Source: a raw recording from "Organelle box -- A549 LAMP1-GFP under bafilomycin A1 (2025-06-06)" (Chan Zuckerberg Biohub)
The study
Live, uninfected A549 human lung adenocarcinoma cells, GFP-tagged at the endogenous LAMP1 gene, were given bafilomycin A1 (5 or 50 nM), a drug that blocks lysosomal acidification, or the vehicle DMSO. Imaging began about 3 h or 20 h after treatment, on a spinning-disk confocal, with nine fields per condition.

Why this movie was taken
It is one field of the 50 nM, 20 h condition (well 03), part of a collection made to compare dose, vehicle and time since treatment. Top left: LAMP1-GFP, a lysosome marker. Top right: brightfield, one plane. Bottom left: nuclear stain. Bottom right: merge, GFP green and nuclei magenta. 0.349 µm per pixel. Only four frames, at 20, 21.65, 22.65 and 23.65 h after treatment; the drug was added before filming, so no untreated state is seen. Cells can move, divide or detach unseen between frames. GFP is a maximum projection that may not span the cells' whole depth. Fluorescence is shown with gamma 0.7 and fixed contrast, and the brightest parts can saturate. Bleaching, drift and focus are uncorrected. Fields of one well may overlap. Nobody chose this field for what it shows.

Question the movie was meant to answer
What are the distribution, size and brightness of LAMP1-GFP structures, and the state of the cells, 20 to 24 h after 50 nM bafilomycin A1, and do they change between frames?

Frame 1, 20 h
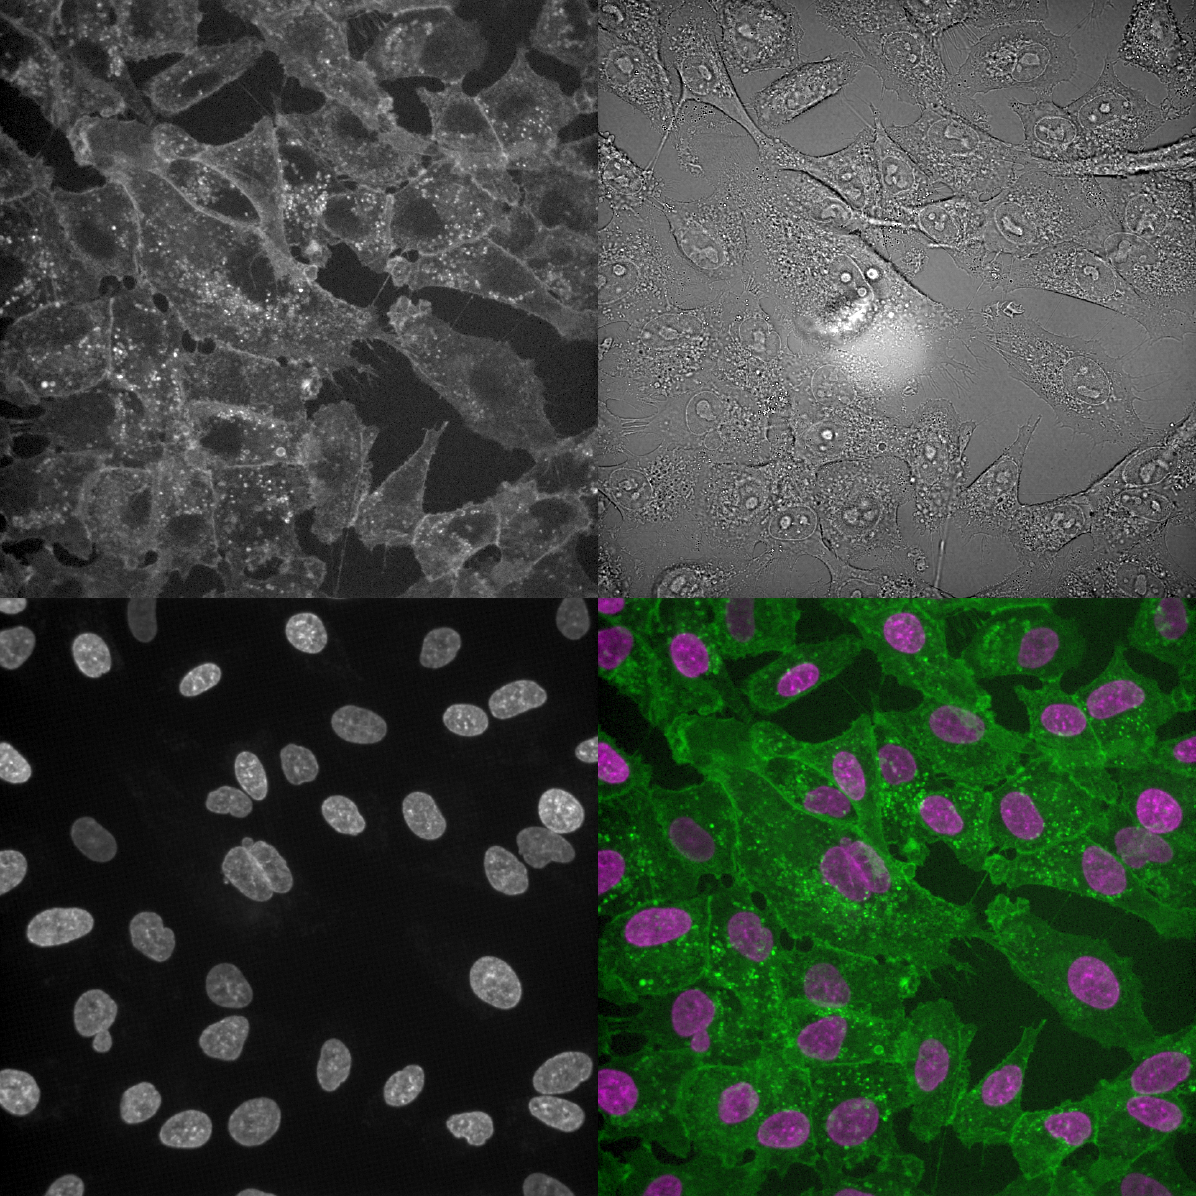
These A549 lung adenocarcinoma cells carry GFP on LAMP1, a heavily glycosylated protein of late endosome and lysosome membranes. Normally the V-ATPase pumps protons into these compartments, activating the hydrolases that digest endocytosed and autophagic cargo. Bafilomycin A1 blocks the pump, so pH rises, digestion stalls and, in many cells, undegraded material accumulates. The movie asks how the LAMP1 compartment and the cells look after 20 h of this block.

The cells remain spread and attached, with intact interphase nuclei and clear nucleoli, so the drug has not caused wholesale death here. LAMP1 marks many separate puncta scattered through the cytoplasm out to the periphery, rather than one tight perinuclear cluster; a few are larger or ring-like, as expected of swollen vesicles. LAMP1 also outlines cell borders and fine protrusions, suggesting a plasma membrane pool, perhaps from lysosome exocytosis or LAMP1 trafficking via the surface. The granular cytoplasm in brightfield would fit stored material, but is not specific to it.

In a vehicle field at the same time, LAMP1 sits mostly in bright clusters beside the nucleus with weaker borders, and a 50 nM field at 3 h still looks much like that. Dispersal and the border pool are therefore probably late effects of the drug, although the vehicle field is sparser and only one was compared. In other cells, peripheral lysosomes tend to have higher pH and an incomplete V-ATPase [PMC12864862], so position and acidification are linked.

One very large cell holds two closely apposed or deeply lobed nuclei with small buds, and another nucleus has a bleb. These probably reflect earlier faulty divisions, common in cancer lines, and cannot be assigned to bafilomycin.

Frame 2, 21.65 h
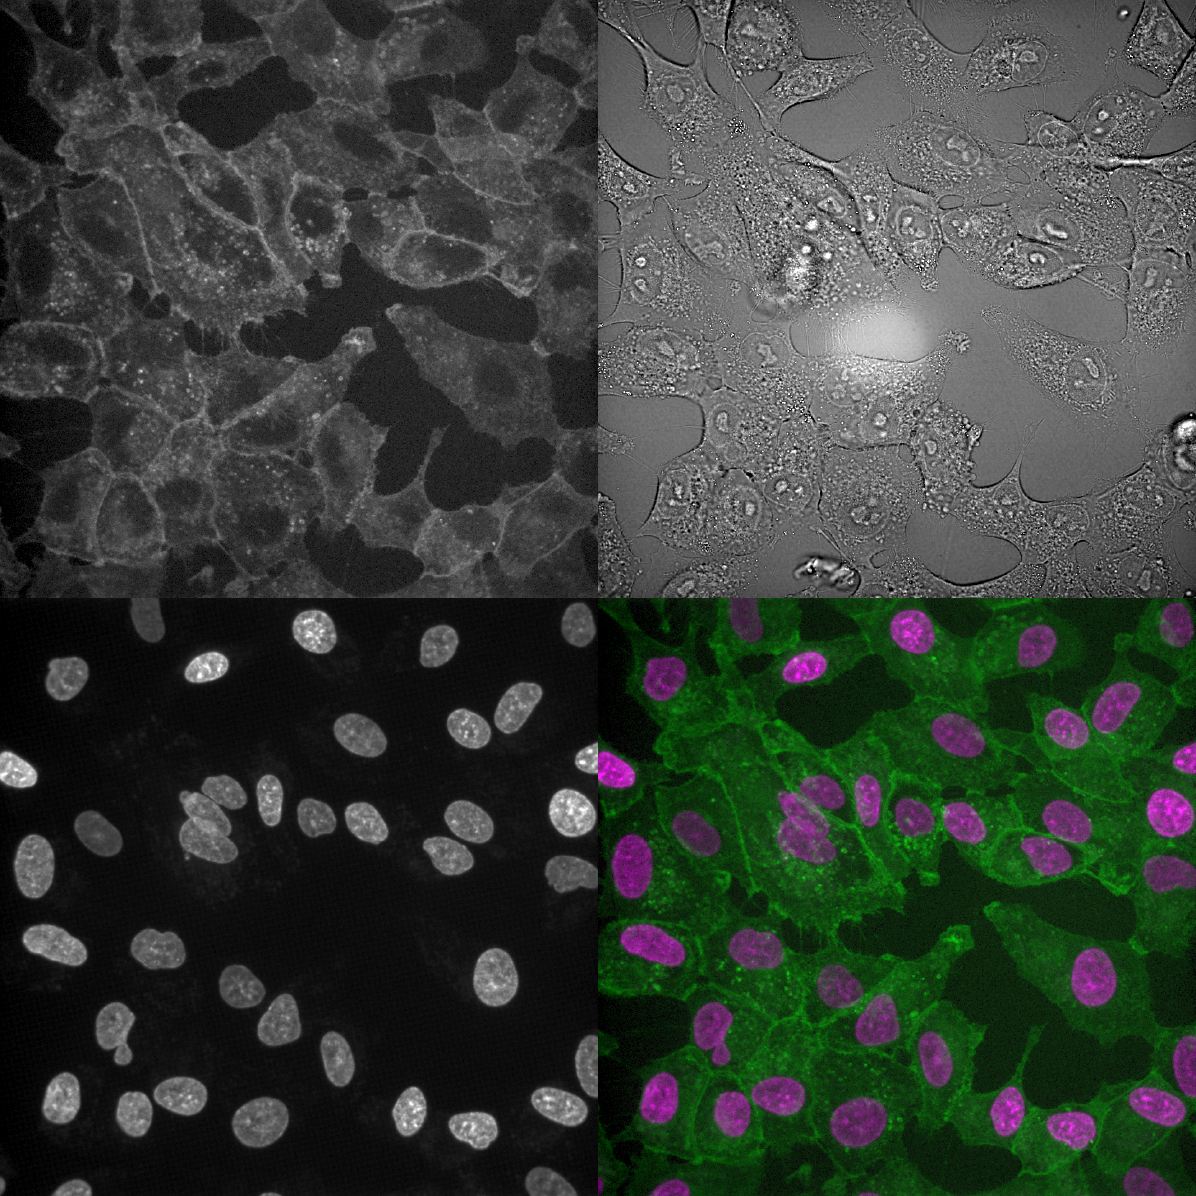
The cells still move and remodel their edges more than 21 h into the V-ATPase block, so they keep enough energy and cytoskeletal control to migrate. The giant cell has pulled back its long front, leaving fine, probably retraction, fibres along the new margin, and its nuclei have turned and travelled about 24 µm toward the rear. A cell below the gap has crawled about 20 µm toward it, past a neighbour that hardly moved, sending out a long process with a ruffled tip; LAMP1 marks an oblique border between the two. The giant cell's two nuclear bodies are now staggered, which favours two nuclei over one lobed one. The blebbed nucleus persists, and no mitotic or fragmented nuclei are visible.

Another cell beside this one has rounded blebs along its gap-facing margin while staying attached. Surface blebs form where membrane lifts off the cortex under contractile pressure, during edge retraction as well as in stress, so they do not show death. Bright rounded bodies have also appeared at the field's edges, possibly detached cells or debris, without a clearly condensed nucleus.

LAMP1 puncta are dimmer and fewer stand out, while cell borders remain clear: the brightest puncta lose about 40% of their signal and the cells overall about 13%. LAMP1 could have moved from vesicles to the surface, but puncta also fade faster than the rest of the cell in vehicle fields. Bleaching or a focus shift therefore needs no drug effect to explain it. Swelling has not obviously progressed.

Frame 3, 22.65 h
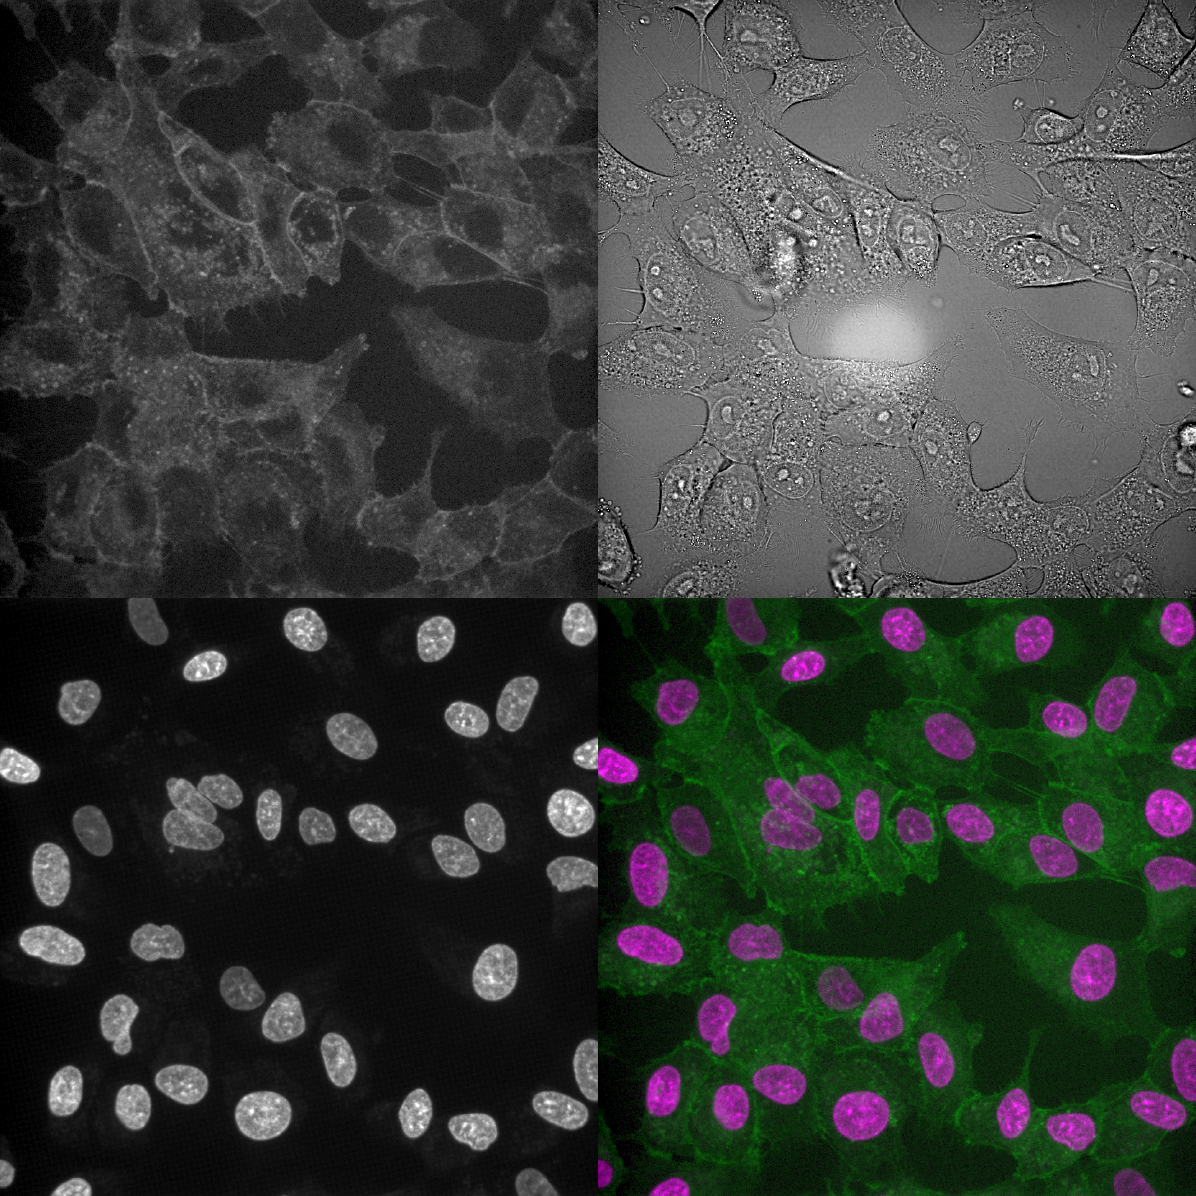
The cells keep rearranging slowly after nearly 23 h of V-ATPase block, with no sign of collective collapse. Their nuclei shift by about 2 µm on average, and the giant cell's by about 5 µm as its front draws back a little further. The cell that crawled toward the gap has lost its ruffled tip and now ends in a tapered point, as if the front has stopped advancing. The straight, probably tensioned, edge facing the gap belongs mainly to its neighbour, and LAMP1 hardly resolves their border along the process. The blebs on the nearby cell have gone apart from one rounded body at its edge, so that blebbing was transient and the cell survived it. At the edge of the field a rounded cell covered in small blebs has come into view, possibly retracting or stressed.

Nuclei remain interphase, and the blebbed nucleus keeps its bud, so this is a lasting shape defect rather than ongoing fragmentation.

LAMP1-GFP has dimmed again, now at cell borders as well as in puncta. This weakens the earlier idea that LAMP1 was moving from vesicles to the surface, which should preserve or raise the border signal. The margins of several flat cells, including the one across the gap, have also become blurred in LAMP1 while staying crisp in brightfield, so a focus shift adds to likely bleaching; real loss of LAMP1 is not excluded. Remaining puncta stay dispersed in most cells; in the giant cell and a neighbour they are clearest around the nuclei. Progressive swelling is not evident.

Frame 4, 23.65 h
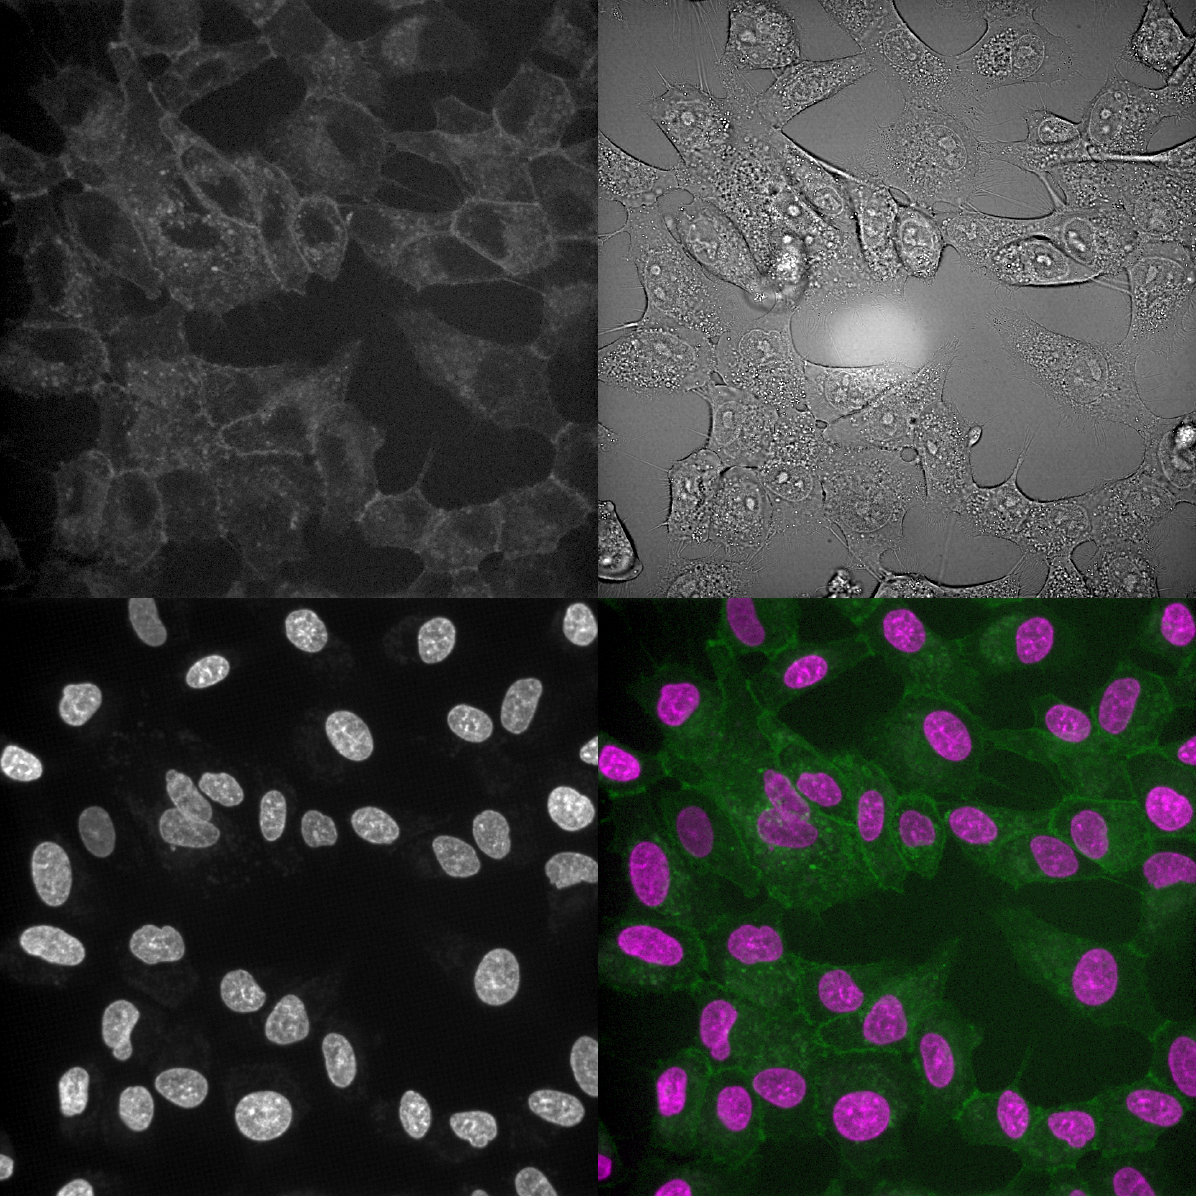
The cells remain attached at the end of the series and move little, with interphase nuclei that shift by about 1 µm, half as much as in the previous hour. Below the gap, the oblique border between the tapered cell and its neighbour is clear again in LAMP1, close to where it lay at 21.65 h, so the two cells have kept this contact. What is new is the dark line along it in brightfield, probably because one cell edge has thickened or slid over the other. The rounded cell at the field's edge has fewer blebs and a smoother outline, which argues against a cell breaking up.

The neighbour's previously dim nucleus has doubled in stain brightness and shows sharp chromatin texture without changing size. It has probably taken up more dye, although better focus could contribute.

LAMP1-GFP has dimmed slightly again, while nuclear signal holds or rises. The nuclear rise does not rule out a focus shift in LAMP1, because dye uptake can raise it independently and flat cell margins are still blurred. Vehicle fields show the same falling LAMP1 and mostly rising nuclear stain, so the decline is not specific to bafilomycin; bleaching with some loss of focus fits best, though LAMP1 loss remains possible. Puncta stay small and scattered, clearest around the giant cell's nuclei, without obvious further swelling. The LAMP1 pattern therefore looks largely settled between 20 and 23.65 h, within what the fading signal can show.

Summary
Lysosomes normally use the V-ATPase to acidify their lumen, so hydrolases can digest endocytosed and autophagic cargo. Bafilomycin A1 blocks that pump. In many cells the undigested cargo then accumulates, though this movie measures neither pH nor digestion.

At 20 h the A549 cells were spread and attached, with intact nuclei and many small, dispersed LAMP1 puncta, a few of them larger or ring-like. LAMP1 also outlined cell borders. By 21.65 h a giant cell, probably binucleate, had withdrawn its broad front and moved its nuclei about 24 µm rearward, while a cell across the gap crawled past its neighbour and extended a ruffled process. That process had become a tapered point by 22.65 h. The oblique border between this cell and its neighbour, seen in LAMP1 at 21.65 h, stood out in brightfield only at 23.65 h. One cell blebbed at 21.65 h and recovered within the hour.

LAMP1-GFP dimmed at each step, puncta more than whole cells, and later at borders too, while nuclear stain held or rose. Vehicle fields fade similarly, so bleaching with some focus shift is the likeliest cause, but LAMP1 loss is possible. I saw no mitosis or clear death, although bright rounded bodies appeared from 21.65 h and a rounded, blebbed cell at the edge from 22.65 h.

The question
The movie answers this partly. The 20 h frame shows the LAMP1 compartment best: mostly small puncta dispersed to the cell periphery, a few enlarged ones, and a border pool. From 21.65 to 23.65 h, surviving visible puncta remain small, and in the giant cell they are clearest around the nuclei. No progressive swelling is evident. Over the series the brightest puncta fall to about 35% of their starting signal and the cells to about 66%; in a 3 h vehicle field the values are 38% and 61%. The fading therefore cannot be read as a drug effect, and it could hide small puncta and distort apparent size or distribution.

Comparison fields help with the 20 h pattern. Vehicle cells, and 50 nM cells at 3 h, hold LAMP1 mostly in bright perinuclear clusters, whereas another 50 nM field of this well at 20 h repeats the dispersed puncta and strong borders. Dispersal and a border pool are thus probably late effects of bafilomycin. One vehicle field per time and different cell densities leave this short of proof. Cells here mostly stay attached with interphase nuclei, whereas most cells in the 20 h vehicle field had rounded up and blebbed by its last frame, so that field is a poor reference for cell health.

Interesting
First, the budded nucleus keeps its bud, about 6.5 µm wide in every frame, but the neck becomes less distinct from 22.65 h. The bud may sit closer to the nucleus or overlap it after rotation. Confidence that it is being drawn in is low; lamin imaging in 3D, every few minutes, would decide.

Second, nuclear movement slows late: the median rate is about 2.3, 2.2 and 1.0 µm per hour over the three intervals, with a few fast cells raising the first. A 3 h vehicle field slows too, so light, handling or crowding is a likelier cause than the drug. V-ATPase inhibitors did reduce migration by about half or more in PC-3 prostate cancer cells [PMC5703614], but this movie cannot test that. Confidence in the slowing is moderate, in its cause low; track several vehicle and unilluminated fields.

Third, faint extranuclear specks of nuclear stain surround many nuclei, most visibly the giant cell's; they are just detectable at 20 h and clearer from 21.65 h. Similar clouds occur in other 20 h bafilomycin fields at 5 and 50 nM, but are scarce in vehicle fields and in 50 nM cells at 3 h. Undigested DNA, mitochondrial DNA, dye held in stored material or autofluorescence could each explain them. Confidence in the specks is moderate, in their identity low; test with unstained cells, DNase after fixation, and LAMP1 and mitochondrial co-labelling.

